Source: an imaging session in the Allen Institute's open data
# Between drops of water: inhibitory cells of visual cortex in a mouse that has not learned its task

This thirsty mouse was supposed to lick when a striped pattern changed. It almost never did. It sat still for much of the hour, and about every two minutes the apparatus gave it a free drop of water. That repeatedly roused a resting animal, and showed how the inhibitory cells of its visual cortex leave the resting state and find their way back.

At rest, the inhibitory network broke into short bursts at about four cycles a second. A small group of cells, concentrated just under the brain's surface, was most active during these periods. A drop of water stopped the rhythm, turned that group down and recruited most other cells. The return took 40 to 50 seconds, about as long as the mouse took to stop fidgeting. Through all of this the same population kept an almost faultless record of which pattern was on the screen, even when nothing had changed for 14 seconds.

## The circuit and the experiment

Inhibitory neurons release GABA and control when, and how strongly, their excitatory neighbours fire. From other work, parvalbumin cells mainly inhibit cell bodies, somatostatin cells inhibit dendrites, and VIP cells inhibit other inhibitory cells. Layer 1, the outermost, has its own types, including neurogliaform cells, which spread slow inhibition over dendrites. All receive signals about arousal as well as about the visual scene.

In this four-month-old female mouse, inhibitory cells of all classes were targeted with the calcium indicator jGCaMP8s, so any assignment to a type below is a guess. A two-photon microscope followed 767 cell bodies in primary visual cortex for an hour, counting apparent duplicates once. They lay in eight planes, each 400 µm wide, from 33 to 303 µm deep, and were sampled 10.7 times a second. The top two planes correspond roughly to layer 1, the rest to layer 2/3. Activity is given as fluorescence above baseline (ΔF/F, in percent), and changes in it as points. The neuropil, the mesh of labelled axons and dendrites between the cells, gave a second signal.

The session belongs to an early stage of training in change detection. A stationary grating stayed on the screen and switched between vertical and horizontal 358 times, typically every 9 seconds. Each orientation came in two versions, half a turn apart, which I take to differ in where the light and dark bars fall.

A prompt lick after a change earned water. The mouse managed this on 13 of 324 opportunities (4%), when spontaneous licking would have given 2 to 3%. After five introductory drops, ten misses in a row brought a free drop at the next change, which happened 29 times. The mouse hardly ran. It was still for 57% of the hour and for 27% shuffled the wheel back and forth, typically at 1.6 cm/s.

## Rest and arousal

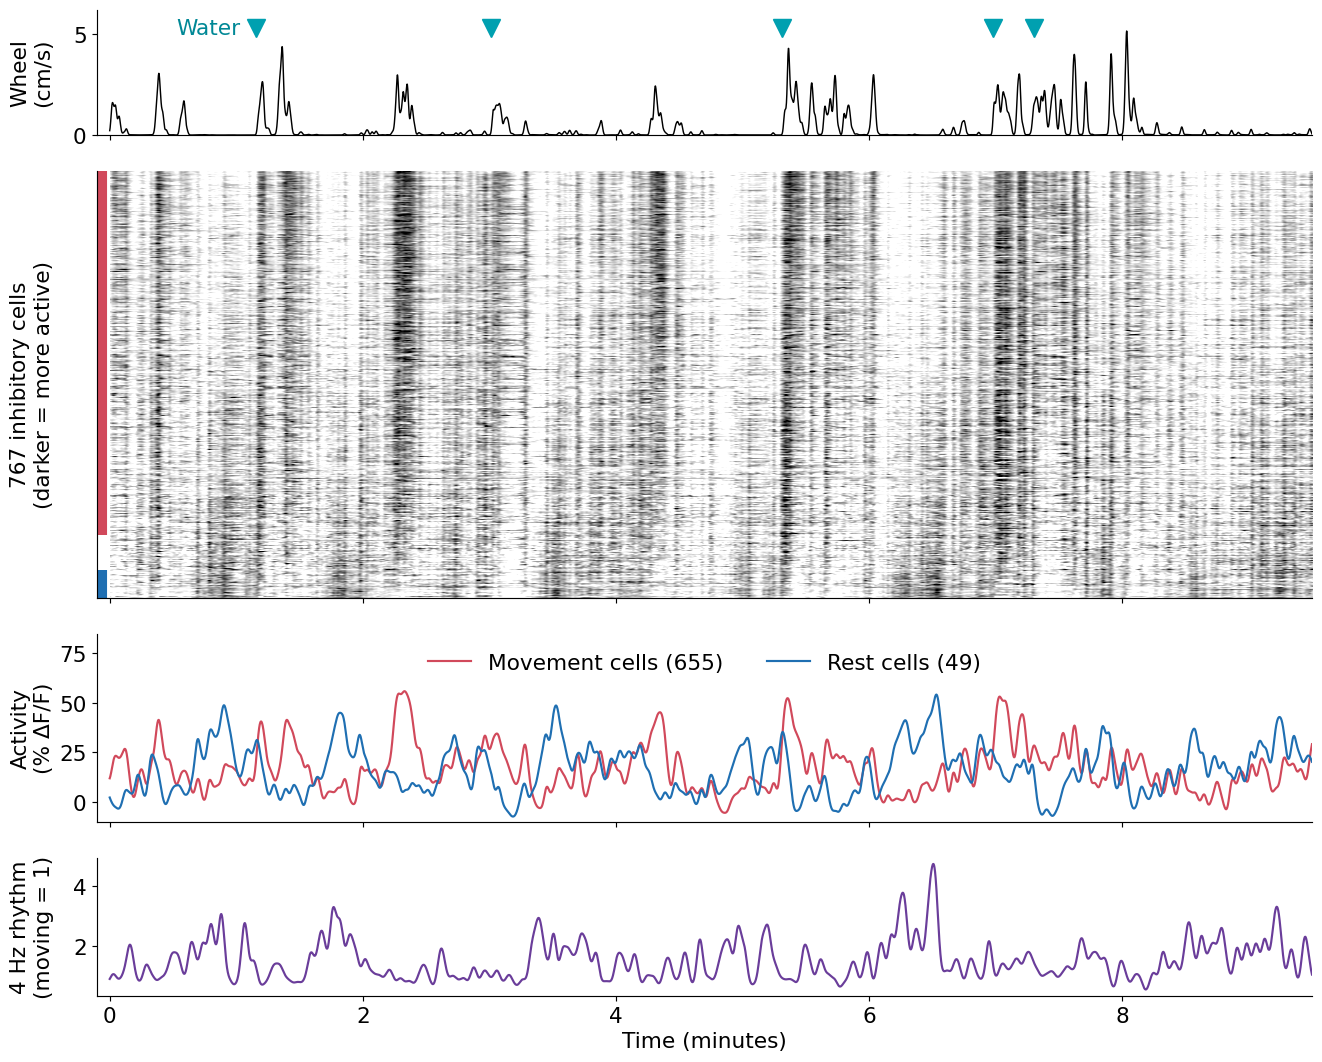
**1. Small movements recruit most inhibitory cells.** The figure shows nine and a half minutes, with cells ordered by their preference for movement. The dark vertical bands are moments when nearly the whole population rose together. Mean activity was 13% during stillness and 34% during movement. In all, 655 cells (85%) were reliably more active during movement, and I call them movement cells. The proportion was 92% between 114 and 227 µm and 71% in the top two planes. It remained 81% overall when the surrounding neuropil signal was subtracted in full.

Running is known to activate VIP, somatostatin and parvalbumin cells during visual stimulation (Pakan and colleagues, 2016). Here a shuffle was enough. The cause is probably the arousal that accompanies movement, carried by acetylcholine and noradrenaline. Speed alone is a poor explanation: in the opening minutes the mouse pushed the wheel backwards persistently while these cells' activity declined.

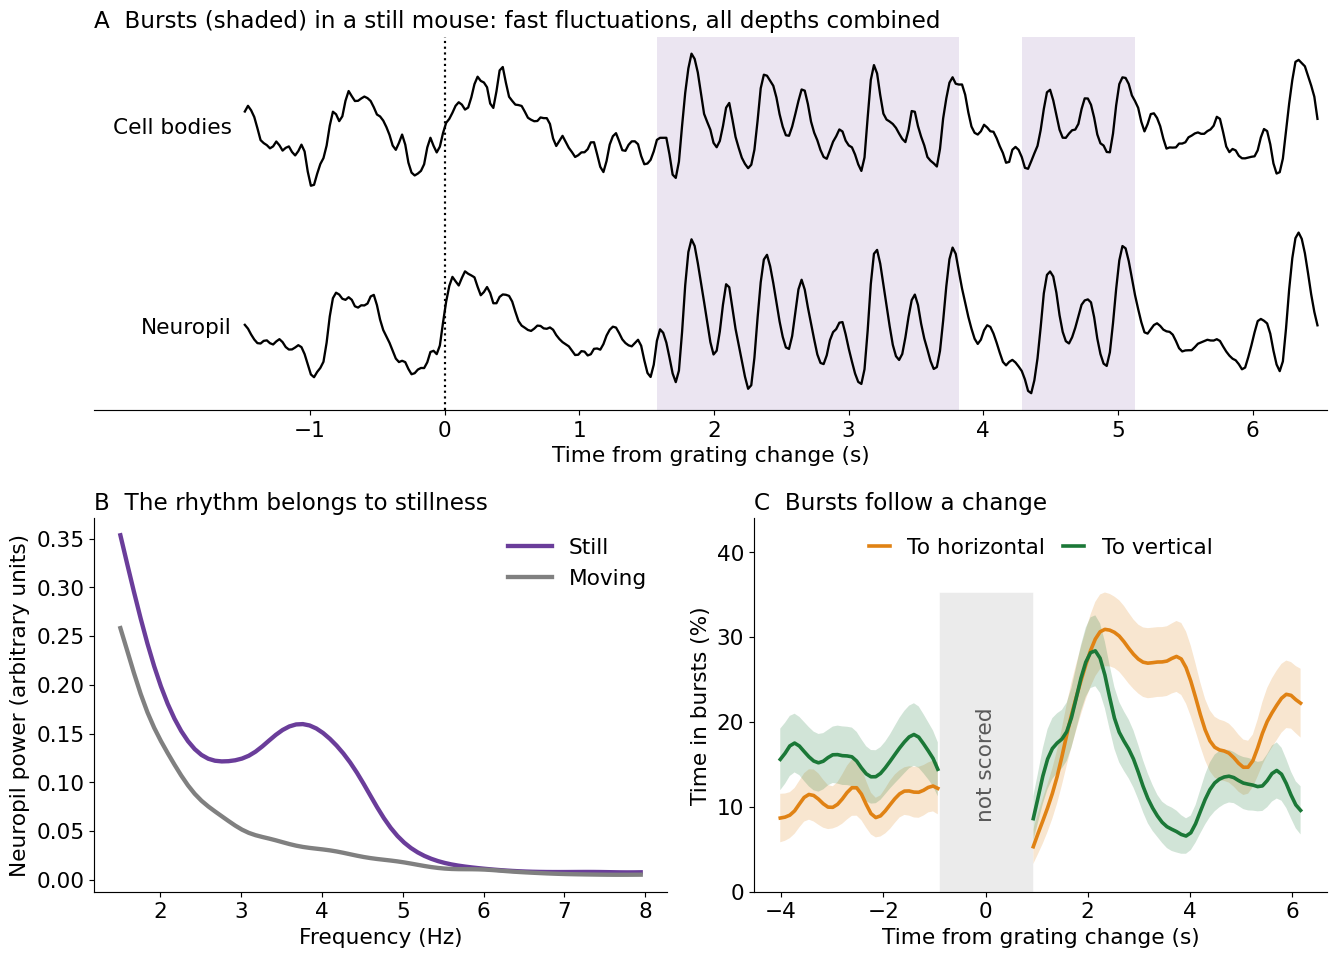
**2. At rest, the network beats at about 4 Hz.** During stillness, cell bodies and neuropil oscillated together in bursts (panel A shows an unusually long one). The rhythm peaked at 3.8 Hz and had 4.6 times more power during stillness than during movement (panel B). There were 400 bursts, counting episodes of about half a second or more that exceeded nearly anything seen during movement. They typically lasted 0.65 seconds, at most 2.8, and filled 15% of still time.

The beat was detectable in 87% of cells, and 99% of those kept within a quarter of a cycle of the common rhythm. In each of four pairs of simultaneously scanned planes, the deeper cells led, by 4 to 15 milliseconds. It was not a simple upward wave, however: the beat came earliest near 200 µm, about 6 milliseconds later in the deepest planes and 16 later in layer 1. Differences in calcium kinetics could also produce such lags.

The grating influenced the rhythm (panel C). In a still mouse, bursts filled about 14% of the time before a change and 23% of the time 1.5 to 3.5 seconds after it. They persisted longer under horizontal stripes, occupying 25% of the interval from 3 to 4.5 seconds, against 9% under vertical stripes. About half of all bursts began more than four seconds after any change.

Breathing can shake the brain at similar frequencies. But shaking should brighten some cells and dim others, reach all depths at once, and be indifferent to stripe orientation. Neuropil is a more serious concern. The rhythm in a typical cell body was only 1.2 times that in its surroundings, and just 23% of cells exceeded 1.5 times. The network rhythm is well supported, but 87% probably overstates how many cells fire with it.

Electrical recordings have described a 3 to 5 Hz rhythm in mouse visual cortex that visual stimuli can evoke, though at high and low arousal alike (Einstein and colleagues, 2017). It has been tied to the loop between thalamus and cortex and likened to the human alpha rhythm (Nestvogel and McCormick, 2022), while others model a similar rhythm as arising within cortex (Gao and colleagues, 2021). This is probably the same phenomenon. It did not behave like accumulating drowsiness. The mouse grew stiller over the hour, yet bursts fell from 19% of still time in the first third to 12% in the last.

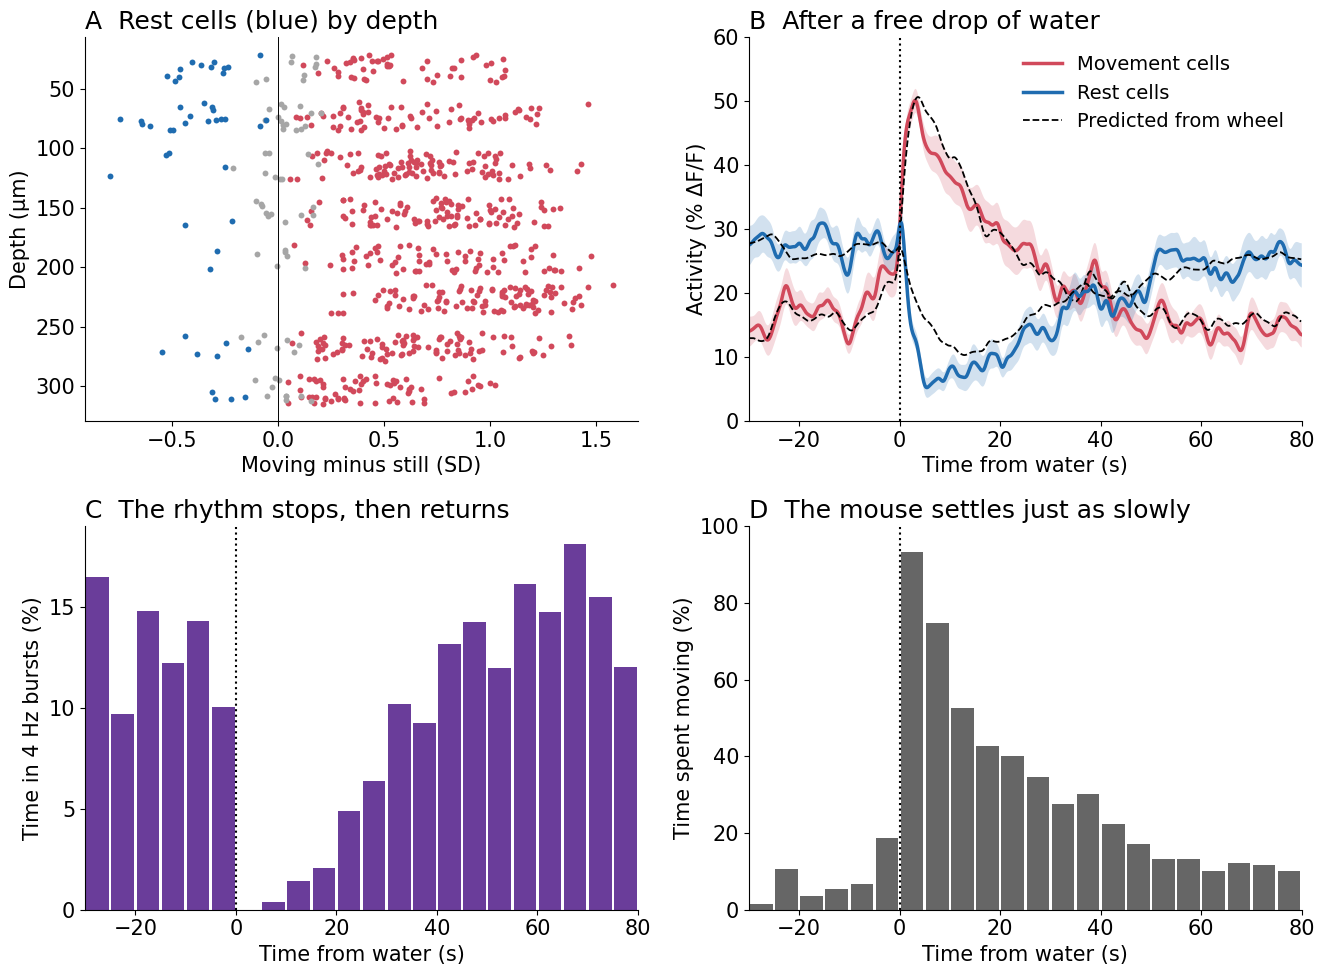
**3. A superficial minority is most active at rest.** Forty-nine cells (6%) were reliably less active during movement. These rest cells made up 16% of the top two planes and under 4% of the deeper ones. They form one end of a continuum (panel A), but a stable one: cells' preferences for movement correlated at 0.90 between the two halves of the session. Pairs of rest cells correlated at 0.29 on average and pairs of movement cells at 0.34, while mixed pairs averaged zero.

Rest cells were tied to the rhythm. Within stillness alone, their activity rose as the rhythm strengthened over several seconds (median correlation +0.37), while that of movement cells fell (−0.24). Superficial rest cells also carried the beat itself, at 2.4 times the amplitude of the surrounding neuropil, compared with 1.3 times for movement cells at the same depths.

Their exact number is uncertain, because subtracting a brightening neuropil can make a steady cell seem suppressed. With no subtraction at all, 20 of the 49 still dimmed reliably during movement, and 16 of those lay in the top two planes. The deeper rest cells also lost most of their link to the rhythm, so they are the doubtful ones.

Bugeon and colleagues (2022) identified inhibitory types by gene expression and found several that favour the oscillating resting state. These included parvalbumin basket cells, one neurogliaform subtype and a putative layer 1 VIP type, although such types on the whole sent less of their axon to layer 1. They proposed that inhibitory acetylcholine receptors turn these cells down during arousal. My guess is that the superficial rest cells here are mostly neurogliaform.

**4. One drop of water unsettles mouse and circuit for most of a minute.** Free drops excited 75% of cells more than an unrewarded change did, and lowered 4%. Movement cells peaked after 3 seconds and were halfway back by 16 seconds (panel B; 95% interval 11 to 26). Rest cells reached their minimum after 6 seconds and needed 33 seconds to get halfway back (24 to 47). Bursts dropped from 12% of the time to under 1% in the first 15 seconds, and regained their former level after 40 to 50 seconds (panel C). Movement and activity also rose somewhat just before the drops, for no evident reason.

The mouse settled just as slowly (panel D). It moved for 44% of the interval from 8 to 30 seconds after a drop, against 6% beforehand, and sometimes earned further water. The cells' relation to recent wheel movement, measured more than a minute after any water, predicted both halfway times: 16 seconds for movement cells and 32 for rest cells (dashed lines in panel B). Only the initial fall of the rest cells was faster and deeper than predicted. The long tail therefore needs no lasting signal specific to reward.

Rest cells did lag behind the body. In still moments 8 to 30 seconds after a drop, typically only 6 seconds after the last movement or lick, they stood at 11%, against 25% in stillness before the drop. Far from any water they behaved similarly, averaging 15% in the first 6 seconds of a pause and 31% after 25 seconds. A motionless mouse can therefore have quite different patterns of inhibition, depending on how long it has been still. Slowly fading neuromodulation is a plausible cause.

Reward is known to activate VIP cells across the cortex early in learning, in a way that arousal does not fully explain (Szadai and colleagues, 2022). Here, most of the response did not need water. Thirty spontaneous movements raised the population by 17 points, compared with 21 for a free drop, and recruited similar cells (correlation 0.68).

Within about half a second of a free drop, well before the typical first lick at 1.5 seconds, the population had risen by 12 points, against 8 for an unrewarded change. The wheel began to move at about 0.6 seconds, so a startle at the valve's sound could account for that. Water also revived licking: 11 of the 13 earned rewards came within 30 seconds of earlier water, when spontaneous licks were much more frequent too.

## What the cells keep of the picture

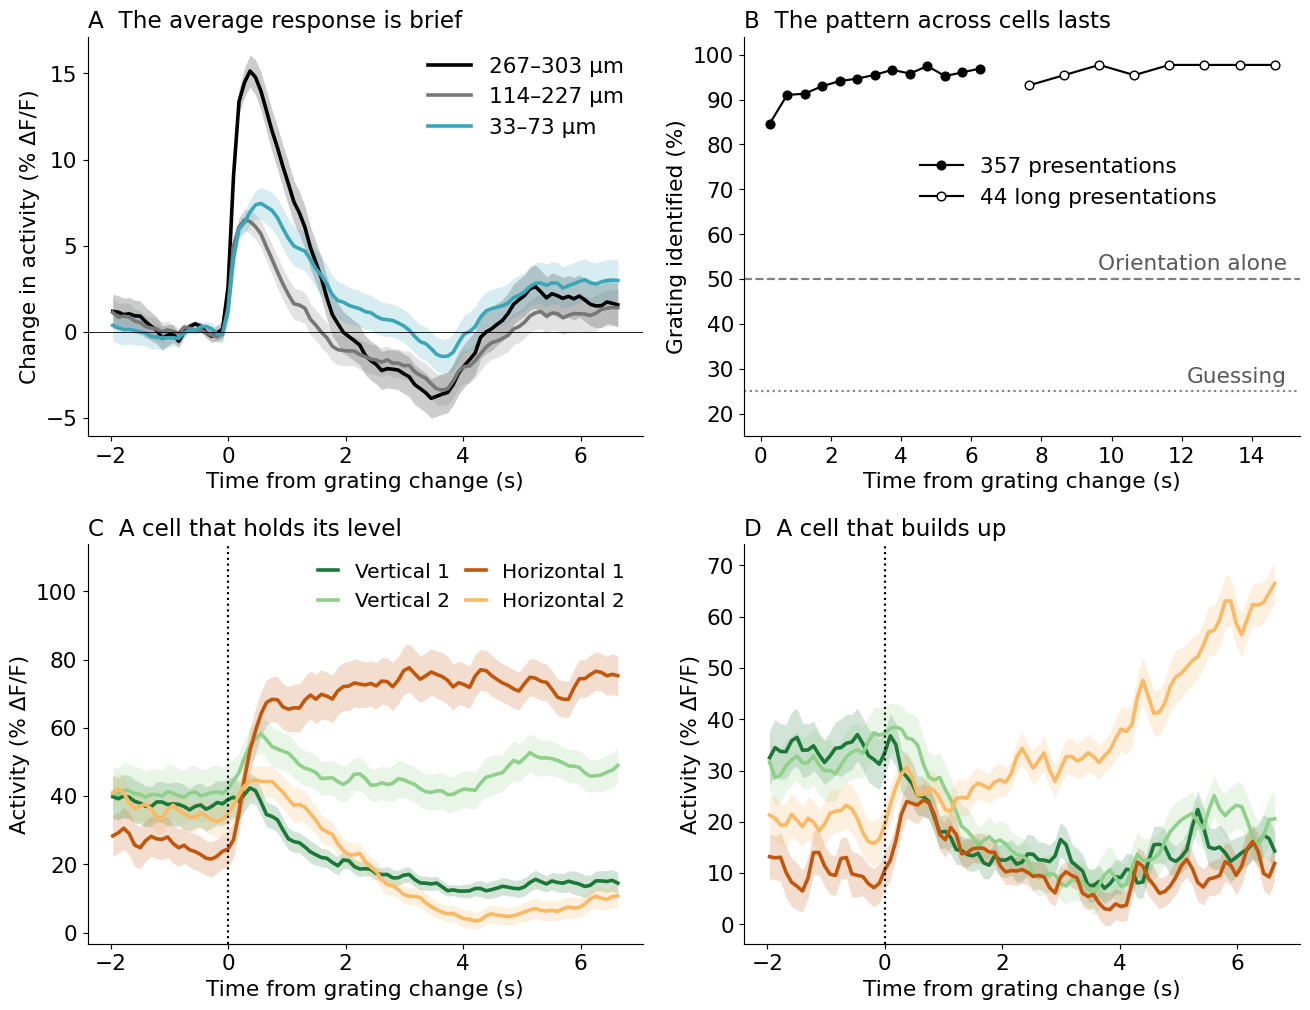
**5. A change evokes a brief response that is strongest at depth.** On the 174 quiet changes, when the mouse neither moved nor licked, 70% of cells were excited by at least one grating. About 2% passed the same test at arbitrary times. The average response peaked at 0.4 seconds, halved by 1.1 seconds and was gone by about 2 seconds (panel A). That average hides a lasting step, up for horizontal stripes and down for vertical ones. Four to 6.5 seconds after a change, the population was about 5 points more active under horizontal stripes.

At 267 and 303 µm, 86% of cells responded and the mean rise was 13 points. Above that, 64% responded and the rise was 6 points. The deeper cells lie closest to layer 4, the main target of the visual thalamus, and probably receive stronger feedforward excitation.

The response did not wear out, measuring 6, 8 and 8 points in successive thirds of the hour. Nor was it detectably larger on the 25 unrewarded changes that came during movement (8.2 against 7.5 points).

One feature is unexplained. Activity dipped about 3 points below baseline and turned upward rather sharply near 3.7 seconds, when no stimulus event was recorded. The dip may come from choosing quiet trials, since it was no longer reliable when trials with movement were included, but the upturn remained.

**6. The average response fades, but the pattern across cells persists.** Between 4 and 6.5 seconds after a quiet change, 63% of cells held different levels of activity for the four gratings. The figure was still 53% after discounting everything a cell shared with its surrounding neuropil.

Half a second of population activity, taken five seconds after a change, identified the grating on 95% of held-out presentations (panel B). Orientation was never mistaken, and all 17 errors confused the two vertical versions. After more than 14 seconds of an unchanging screen, the cells still identified 43 of 44 gratings. The pattern from the first third of the hour identified 93% of gratings in the last third.

Unexpectedly, the cells distinguished the two horizontal versions almost as often as they distinguished orientations. Over all presentations, orientation mattered to 51% of cells, the horizontal version to 48% and the vertical version to 21%. The horizontal versions divided the cells fairly evenly, 202 preferring one and 167 the other, which argues against a general difference in brightness or arousal. The vertical versions divided them 119 to 39, and one tended to leave the whole population less active.

Panels C and D show two of the most selective cells, both at 267 µm. One steps to a level and holds it, and the other climbs for six seconds. Across the population, the difference between versions grew from the second to the sixth second, by a factor of 1.3 for horizontal gratings and 1.8 for vertical ones. In firing inferred from the fluorescence only the vertical difference grew, so slow accumulation of calcium may explain the rest.

The pattern survived the changes of state. Orientation could be read with over 99% accuracy during stillness, movement and bursts alike. The two versions could be told apart 96 to 100% of the time during bursts and 91 to 100% during movement.

The likely mechanism is that each cell receives sustained input reflecting whether a light or a dark bar covers its receptive field. Inhibitory cells are often described as pooling their neighbours indiscriminately, but any pooling here did not erase the difference between versions. Small sideways eye movements could keep refreshing the input. They would shift vertical bars across the retina while sparing horizontal ones, which fits the errors. Against that idea, the vertical versions were not reliably harder to distinguish when the mouse moved (91% against 93%). Eye position was not available.

**7. Even the least visual cells carry the picture.** One hundred cells (13%) showed neither a clear response nor a sustained preference on quiet changes. They made up 16% of the upper six planes and 3% of the deepest two, and 88 of them tracked movement or rest, much like other cells. But together they identified the grating on about 70% of the remaining presentations, where guessing gives 25%. About half showed a preference of their own once all presentations were counted and movement was discounted. Their visual input is probably weak rather than absent, and masked by larger swings of state.

**8. Shared activity is widespread, while visual preferences are intermingled.** The average pair of cells correlated at 0.27, or 0.18 with the neuropil subtracted in full. For cells in adjacent planes, correlation fell only from 0.33 at sideways separations under 50 µm to 0.27 beyond 300 µm. Depth mattered more. Cells nearly above one another fell from 0.33 in adjacent planes to 0.23 when 180 to 270 µm apart. Grating preferences were barely shared even by cells within 50 µm sideways in different planes (correlations of 0.03 or less). This fits a state signal broadcast across the whole patch and received differently by the cell types of each layer, with visual preferences set by each cell's own connections.

## What this suggests

In this one mouse, inhibition carried two largely separable things. Its overall level, its rhythm and the balance between rest cells and movement cells mainly followed the animal's state. Its fine pattern followed the picture, and held through those swings. The mouse's failure at the task was therefore not for want of visual information in this patch of cortex. Indeed, the resting mouse twitched the wheel after 48% of unrewarded changes, against about 15% of comparable moments without one.

What the rest cells do is a guess, since no excitatory cells were recorded and nothing was manipulated. Layer 1 is where feedback from other areas reaches the dendrites of excitatory cells. If rest cells inhibit those dendrites, each bout of arousal lifts one source of inhibition, even as most neighbouring inhibitory cells grow more active. After water this lasts about half a minute, spanning the next three or four grating changes. That could be a period in which an untrained cortex is more open to learning that the changes matter.

